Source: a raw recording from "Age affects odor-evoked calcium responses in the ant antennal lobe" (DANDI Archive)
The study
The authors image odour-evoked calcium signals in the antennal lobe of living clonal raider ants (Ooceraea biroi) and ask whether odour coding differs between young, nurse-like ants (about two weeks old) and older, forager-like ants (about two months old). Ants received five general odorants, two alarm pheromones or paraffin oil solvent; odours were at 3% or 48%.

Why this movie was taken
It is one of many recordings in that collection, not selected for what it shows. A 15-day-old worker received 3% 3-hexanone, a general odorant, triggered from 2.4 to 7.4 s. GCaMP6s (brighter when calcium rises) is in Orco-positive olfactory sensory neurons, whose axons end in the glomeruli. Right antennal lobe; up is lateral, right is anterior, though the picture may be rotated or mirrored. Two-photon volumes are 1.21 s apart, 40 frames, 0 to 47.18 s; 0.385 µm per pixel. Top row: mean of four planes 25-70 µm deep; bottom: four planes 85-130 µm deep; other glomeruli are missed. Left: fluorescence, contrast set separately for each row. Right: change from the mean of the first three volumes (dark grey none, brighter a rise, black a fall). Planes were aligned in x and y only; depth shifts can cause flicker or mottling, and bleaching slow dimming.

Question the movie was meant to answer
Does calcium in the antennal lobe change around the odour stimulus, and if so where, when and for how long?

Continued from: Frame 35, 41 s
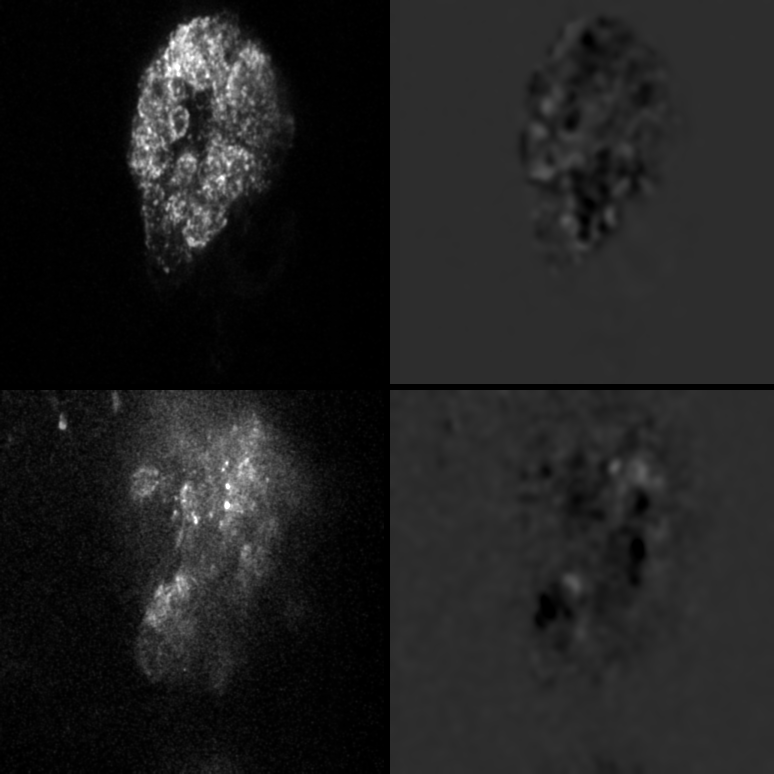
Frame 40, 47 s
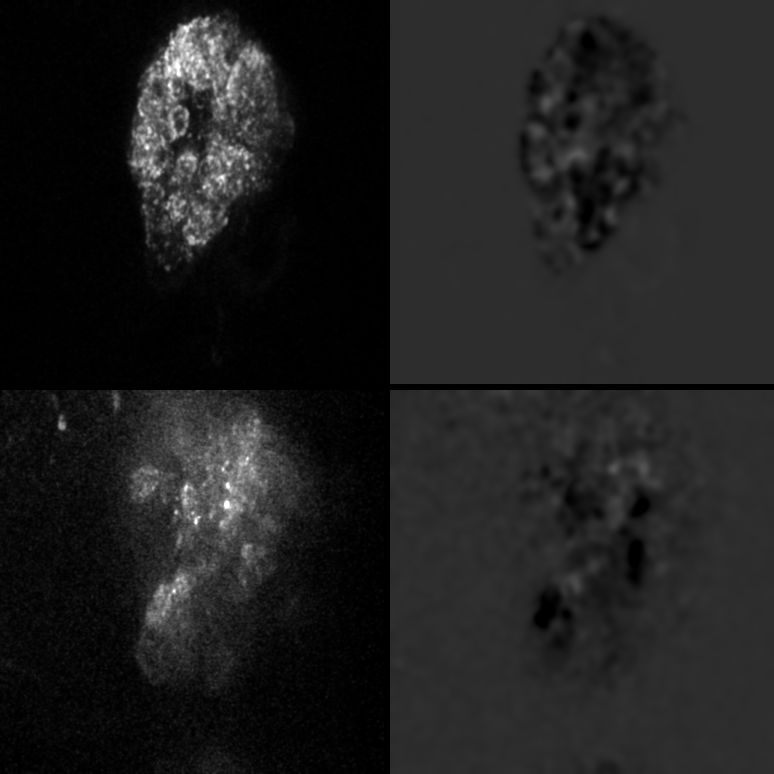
The sensory terminals in the deep lobe end near rest, with no new response nearly 40 s after the valve closed. The patch on the elongated glomerulus's side brightens briefly at 42 s, alongside faint streaks elsewhere in the deep lobe, then falls back to weak spots by 47 s, so this is probably movement rather than renewed firing. By 46-47 s the shallow lobe looks much as it did at 35-39 s, yet the elongated glomerulus, about 20% up then, is now only about 2% up. Its surroundings lose only about 5 points over that time, so some of the late loss was probably calcium decline and not only a new slice.

The sharp falls beside it and in the large group stay in place. A lasting depth offset explains these better than inhibition, which should not be confined to glomerular edges; bleaching may add to them.

Overall, 3-hexanone probably raised calcium in a few deep glomeruli from about 6 s, with peaks at 8-11 s, outlasting the pulse. The foci in the large group had roughly halved by 16 s, whereas the elongated glomerulus declined through at least 25 s; movement leaves its full duration uncertain. One compact shallow patch probably rose with them, while the other shallow glomeruli gave no convincing response, although movement could mask a weak one.

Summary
Olfactory sensory neurons bind odour with receptors that pair with Orco, then send spikes to axon terminals in antennal lobe glomeruli, where calcium entry triggers transmission to projection neurons and local interneurons. GCaMP6s reports that terminal calcium. At 0-2 s the terminals were at rest. Deep rises began at 6 s, led by the elongated glomerulus (about 20%) and mixed with tissue movement. By 8 s they were separate compact rises: the elongated glomerulus and two foci in the large group across the lobe (about 40%), a weaker patch, and a rounded glomerulus at the far end of the lobe (about 20%) that also filled in raw fluorescence. One compact shallow patch rose with them. The foci roughly halved by 16 s, and the rounded glomerulus was near baseline by 33 s. The elongated glomerulus fell slowly while the tissue was steady, from about 39% at 17 s to 24% at 25 s, and lost the rest by 41 s. The brain shifted repeatedly, probably in depth, redrawing rims and producing paired rises and falls. By 47 s only weak rises remained, with fixed falls at glomerular edges that are probably displacement and some bleaching rather than inhibition.

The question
Mostly answered for where and when, only partly for how long. Calcium probably rose in the sensory terminals of a few deep glomeruli during 3-hexanone delivery, starting around 6 s and peaking at 8-11 s. The rounded glomerulus gives good evidence because it fills as a unit; the elongated one has the highest peak. The rises outlasted the pulse, clearly to 12-16 s and probably to at least 25 s in the elongated glomerulus; what remained at 33-39 s is uncertain. Most shallow glomeruli showed only mottling, but one patch outside the ringed glomerulus stayed about 30% up even when mottling was weakest, a probable response. In another 3-hexanone trial of this ant, rises appeared at the same deep sites by 7-8 s, before a much larger signal spread through the deep lobe with strong movement. In its ethylpyrazine trial the rounded glomerulus and the weak patch stayed flat, while one focus of the large group and the elongated site rose by about 30% as the tissue drifted. Selectivity for 3-hexanone is therefore most credible in the first two, and no solvent trial was compared.

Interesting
1. Deep glomeruli recover at different rates: at 22 s the elongated one keeps about 80% of its peak and the rounded one about 40%. Receptor types may differ in how long they fire, or terminals in calcium clearance. Confidence is moderate. Repeated pulses of different lengths, with three-dimensional motion correction and antennal recordings, would test this.

2. Labelled terminals form bright puncta around some deep glomeruli at rest, whereas the rounded glomerulus is dim at 0 s and fills diffusely at 8 s. Neuron classes may differ in terminal arrangement or resting calcium. The rims are clear, but the explanation is a guess. A calcium-insensitive marker with synaptic staining, or electron microscopy, could separate structure from calcium.

3. The brain moved around 6 s, during odour delivery. The ant may have reacted to odour or airflow, but a shift of similar size came at 2 s, as the odour was only being triggered, and larger ones came long after the pulse, so confidence is low. Filming the antennae and body during odour, solvent and no-flow trials would show whether movement is evoked.

